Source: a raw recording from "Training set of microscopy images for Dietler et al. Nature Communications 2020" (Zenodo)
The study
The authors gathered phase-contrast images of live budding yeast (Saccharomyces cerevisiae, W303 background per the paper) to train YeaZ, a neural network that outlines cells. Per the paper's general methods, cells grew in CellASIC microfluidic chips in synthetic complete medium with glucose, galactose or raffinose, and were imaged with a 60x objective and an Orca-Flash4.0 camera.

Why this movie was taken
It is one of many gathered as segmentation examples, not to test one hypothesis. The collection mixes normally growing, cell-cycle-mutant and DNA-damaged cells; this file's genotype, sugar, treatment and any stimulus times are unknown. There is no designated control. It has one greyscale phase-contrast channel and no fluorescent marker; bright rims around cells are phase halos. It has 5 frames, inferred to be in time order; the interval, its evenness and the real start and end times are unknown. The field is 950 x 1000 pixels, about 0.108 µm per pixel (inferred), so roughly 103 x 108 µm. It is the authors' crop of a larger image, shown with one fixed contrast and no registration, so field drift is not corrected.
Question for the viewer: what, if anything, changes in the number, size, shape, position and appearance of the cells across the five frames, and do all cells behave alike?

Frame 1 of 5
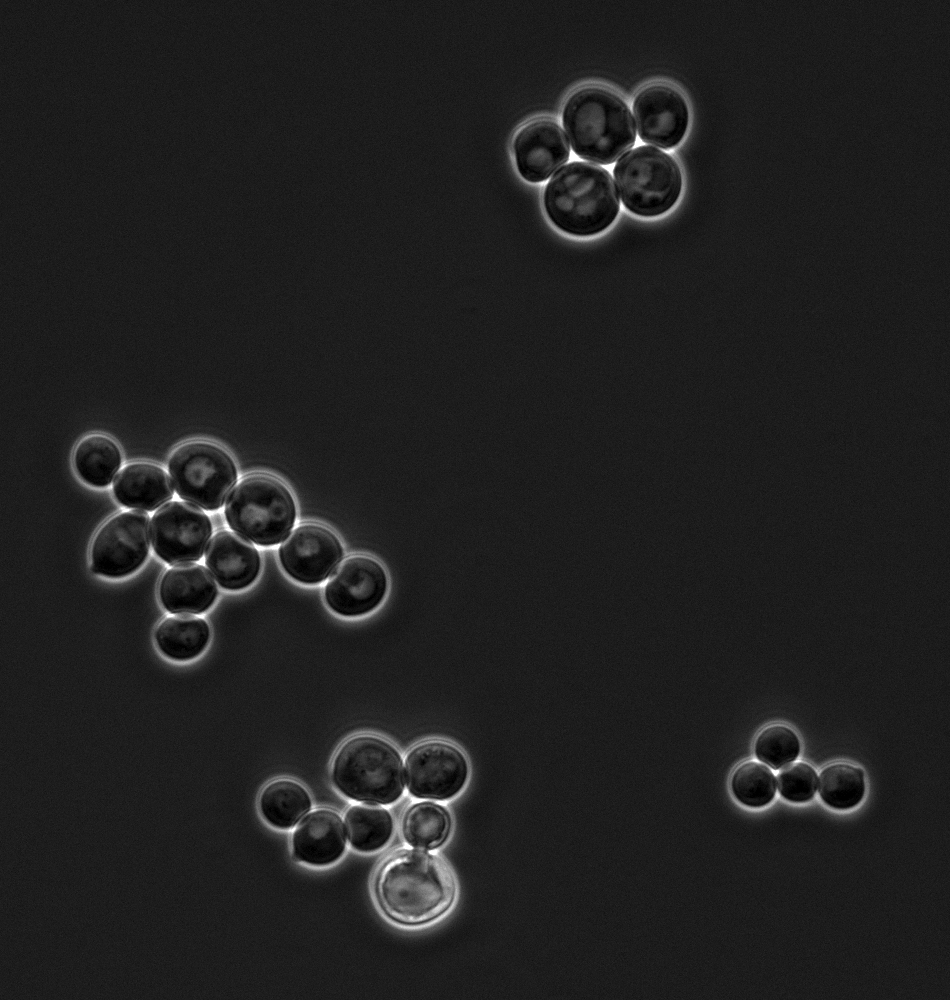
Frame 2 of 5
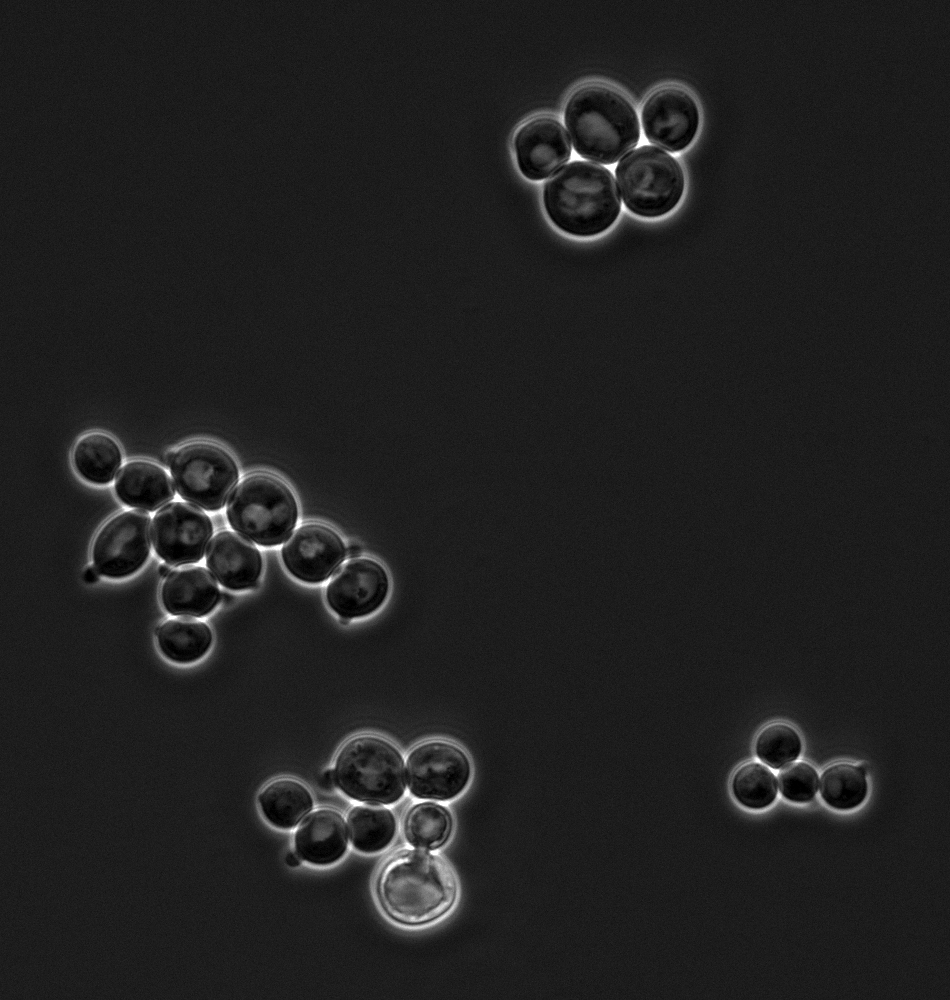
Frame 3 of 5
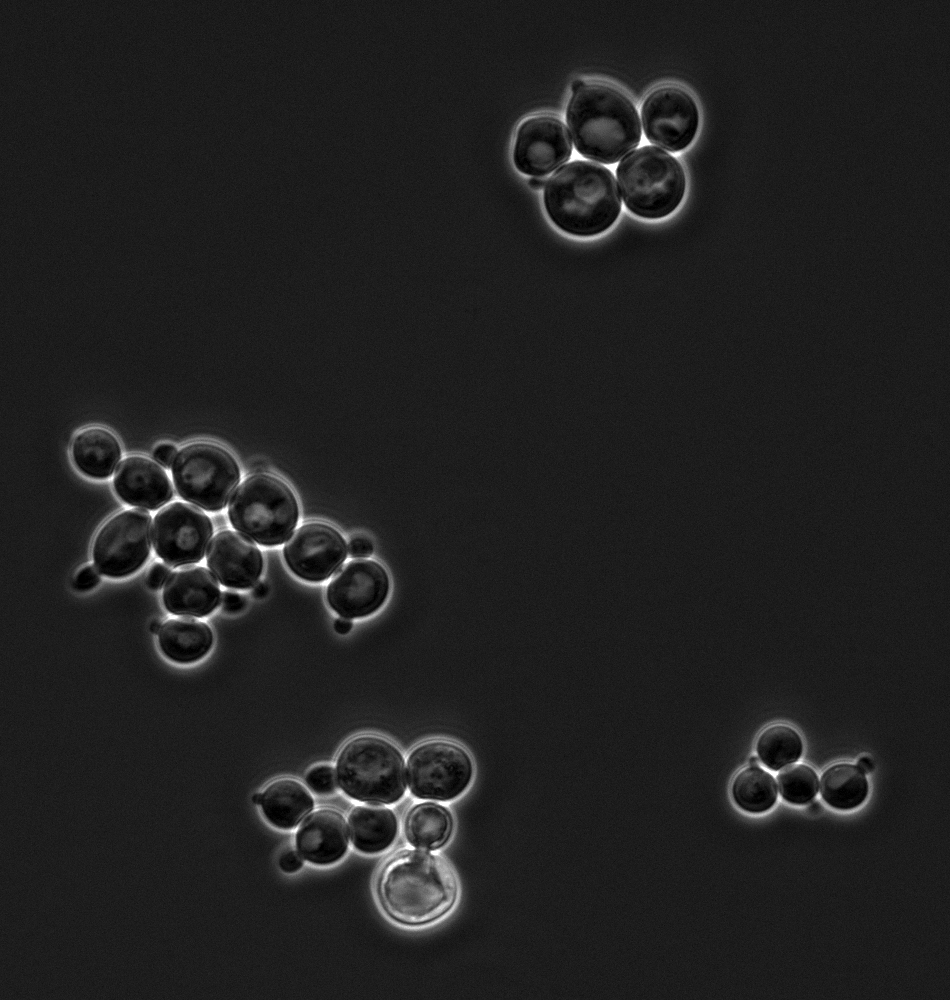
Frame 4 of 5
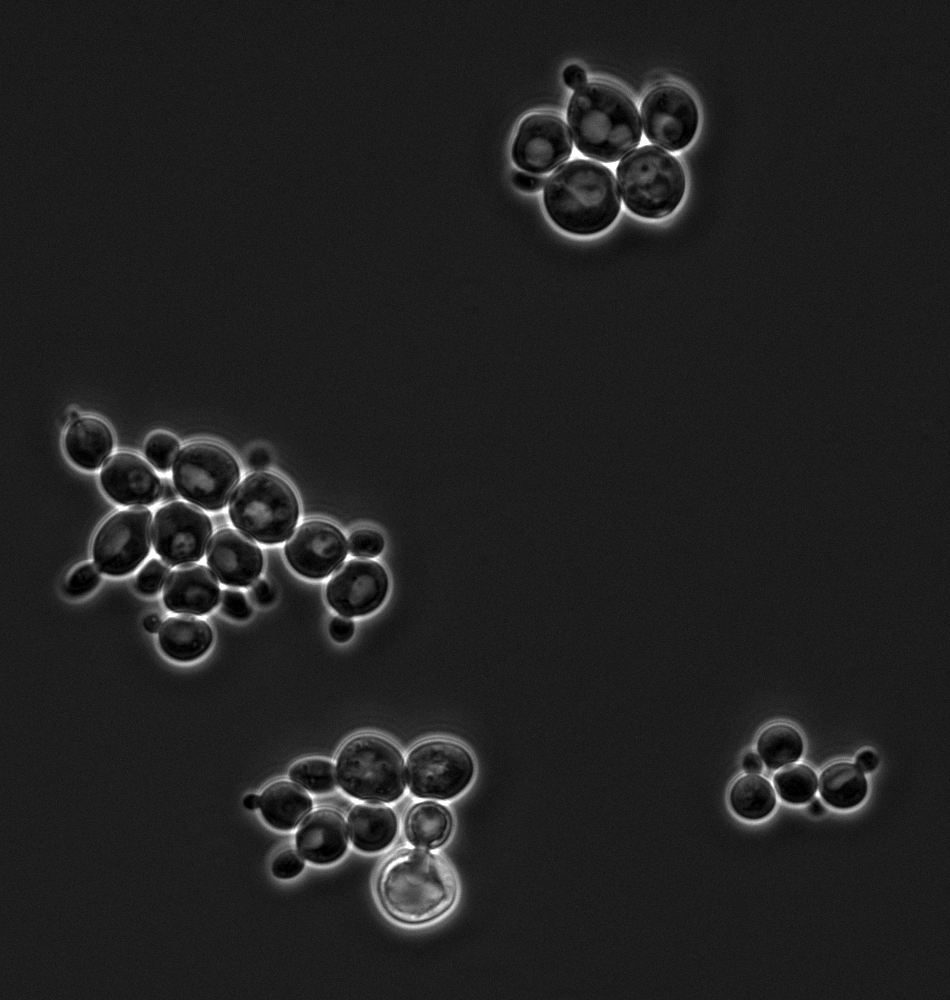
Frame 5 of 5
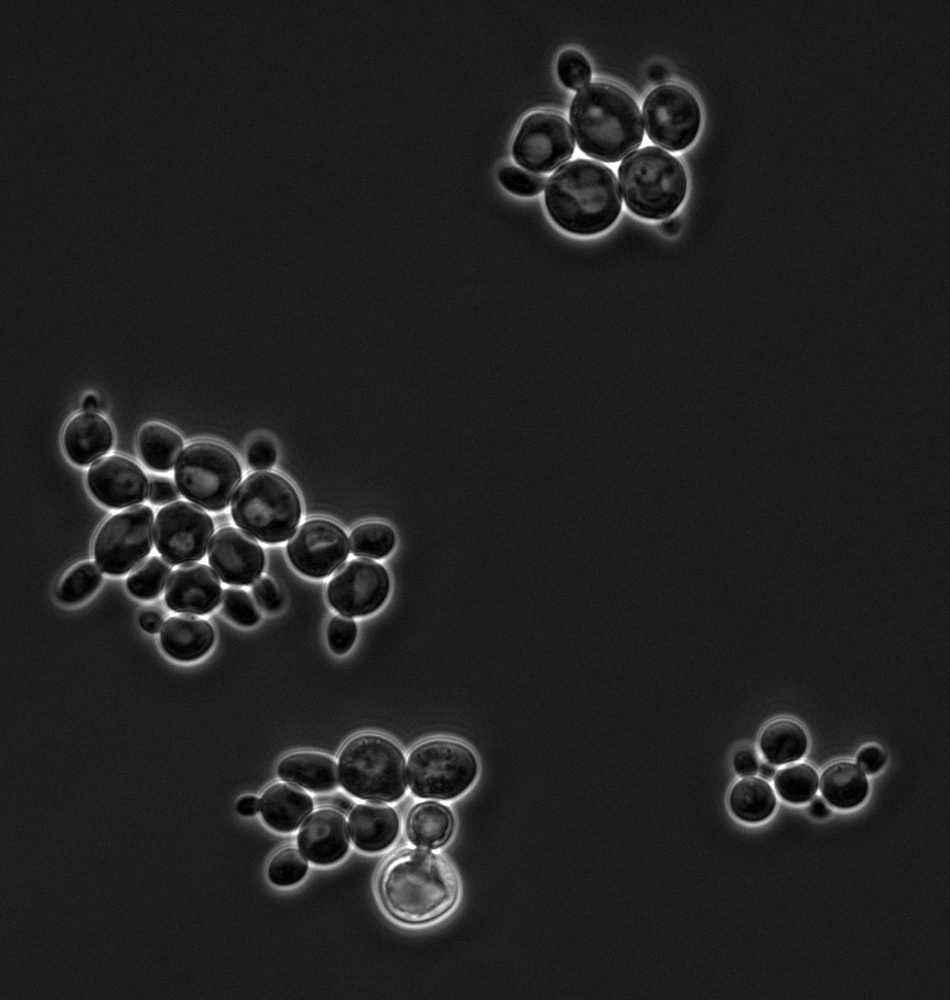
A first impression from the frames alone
Several mothers taper toward the bud site, as if polarised growth began before or broadened around the bud. The tapered cell is already pointed in frame 1. The small left cell of the seven-cell colony has a point in frame 2 before a distinct bud at that tip. The outermost cell of the largest colony and the top large cell of the five-cell colony look rounder early, then egg-shaped toward their buds by frames 4-5. A normal bud usually emerges from a rounded mother through a narrow septin-defined neck. Tapering could be residual pheromone projections after release, prolonged polarised growth in a G1 arrest such as G1-cyclin depletion, or an imprint of neighbours. The free-facing tips argue against crowding alone.

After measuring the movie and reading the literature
Pointed yeast mothers are mostly newborn buds
In 12 measured yeast cells the "points" are narrow, bud-sized bumps that become ordinary buds, and no large tapering of the mothers develops, although a bulge of about 0.1 micrometre would have been missed.

Tests that could not be run come first: no frames precede frame 1, no control movie exists, and septins, Cdc42, genotype and treatment are unrecorded. Cause is therefore untested, and taper that arose before filming cannot be dated.

The first reader saw several mothers taper toward their buds and suggested growth that begins before, or spreads around, the bud. In 12 mothers (9 here, 3 in crop 3), I measured how wide each point is. At first sight the break in the halo is 0.88-1.62 um, median 1.19; in frame 5 it is 1.06-1.77 um, median 1.58. The points are thus as narrow as, or narrower than, the later bud base in 10 of 12, and 2-9% wider in two. Enlarged, the pointed cell of the largest colony and the small left cell of the seven-cell colony each carry a nub that is a bud one frame later. A tip "before a distinct bud" is the bud starting.

Do mothers then turn egg-shaped? The clearly tapered cell is elongated (axis ratio 1.39), but from frame 1. The two candidate outermost cells barely change (1.12 to 1.13; 1.25 to 1.25) and the top five-cell-colony mother goes from 1.12 to 1.15. With the bud left out, flanks move no more than at other directions of the same cell in 43 of 44 cell-frames from 11 mothers. Artificial tapers show what this can see: 0.3 um is found in 8-10 of 12 mothers, 0.1 um in only 2-3.

Several results lean the other way. Pooled, the bud side exceeds other directions by 0.03-0.04 um in frames 2-3 (8-9 of 12 mothers, p about 0.04, uncorrected), a third of a pixel. Flanks sharpen in four mothers, briefly in one. One crop-3 mother has a broad early bump that relaxes. In frame 1, bud-site flanks are already more curved than other free arcs in 7 of 8 mothers, though bumps had begun in four. Pole budding, halo distortion, focus or slight early polarised growth could each explain these.

Pheromone projections are unlikely because the points are narrow and become buds. The source group does use CLN-deprivable strains, and block and release would fit the near-synchronous budding seen by eye, but this is inference. The single phase plane involves no projection or averaging; halo blur probably makes nubs look conical.

The nearest paper opened, PMC7289848, measures mother curvature at bud emergence but to explain septin ring size. Nothing new is established: this is ordinary bud emergence in the cells measured, with a sub-0.1-um effect left open.

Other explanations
1. Residual pheromone projections: about 2%. For: pointed cells. Against: in most measured mothers, e.g. S7, LR and Top5, no point was present in frame 1; points are about 1 um wide and become necked buds; the paper's pheromone-arrested image is from another study.
2. Polarised growth that begins before or spreads around the bud (first reader's idea, e.g. after G1-cyclin depletion): about 10%, only as an effect of about 0.1-0.2 um. For: the measurements against my reading above; frame-1 curvature in 7 of 8 could be earlier polarised growth, since nothing before frame 1 was filmed. Against: no cell with a clear sustained taper beyond null; o3TM relaxes. Focus change, cell tilt or an out-of-plane bud (LR5) could also give it.
3. Neighbour imprint: contributes to static angular outlines (flattened contacts); does not explain free-facing points.
4. Budding at a pre-existing curved pole: likely contributor, about 60%; not separable from rival 2 without earlier frames.
5. Reading artefact, the bud merged into the mother outline by eye: likely contributor to the first reading; the flank measures omit the 15 degrees around the bud, but halo distortion by the bud may remain.

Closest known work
Nearest opened: PMC7289848 (passages). Same: phase outlines, local radius of mother curvature and septin ring diameter at bud emergence. Differs: asks what sets ring size and finds cell volume the main predictor; the passages read do not report mothers tapering over time. PMC7665014 (passages): same data, elongation against area, not outline at the bud site. PMC2291192 (passages): septin and G1-cyclin mutants without a well-defined neck; here necks are narrow. PMC13721752 (passages): OPTO-Cln2 arrest and release with synchronous budding. PMC3730058, PMC7328677: abstracts in search only. Left as new: nothing established; only an unproven third-of-a-pixel bud-side excess.

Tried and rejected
A first null taken from the arcs used for alignment made Top5, LR5 and o3TM look strongly significant; those arcs were fitted, so it was biased. Refitting at each control axis removed nearly all single-cell significance, though that null is broad because neighbours deform the outline; a check therefore measured its power. My first draft said every bump gap widens; L4 and UL narrow slightly, so this was corrected. T f5 and UL f4-f5 fits are unreliable (null sd 0.39-0.52 um). Image artefacts: one 2D phase plane, no projection or averaging; shifts <=1.75 px per frame were removed. Five frames with unknown interval and no frames before frame 1 hide any earlier taper. Literature searches found no specific report of mother tapering.

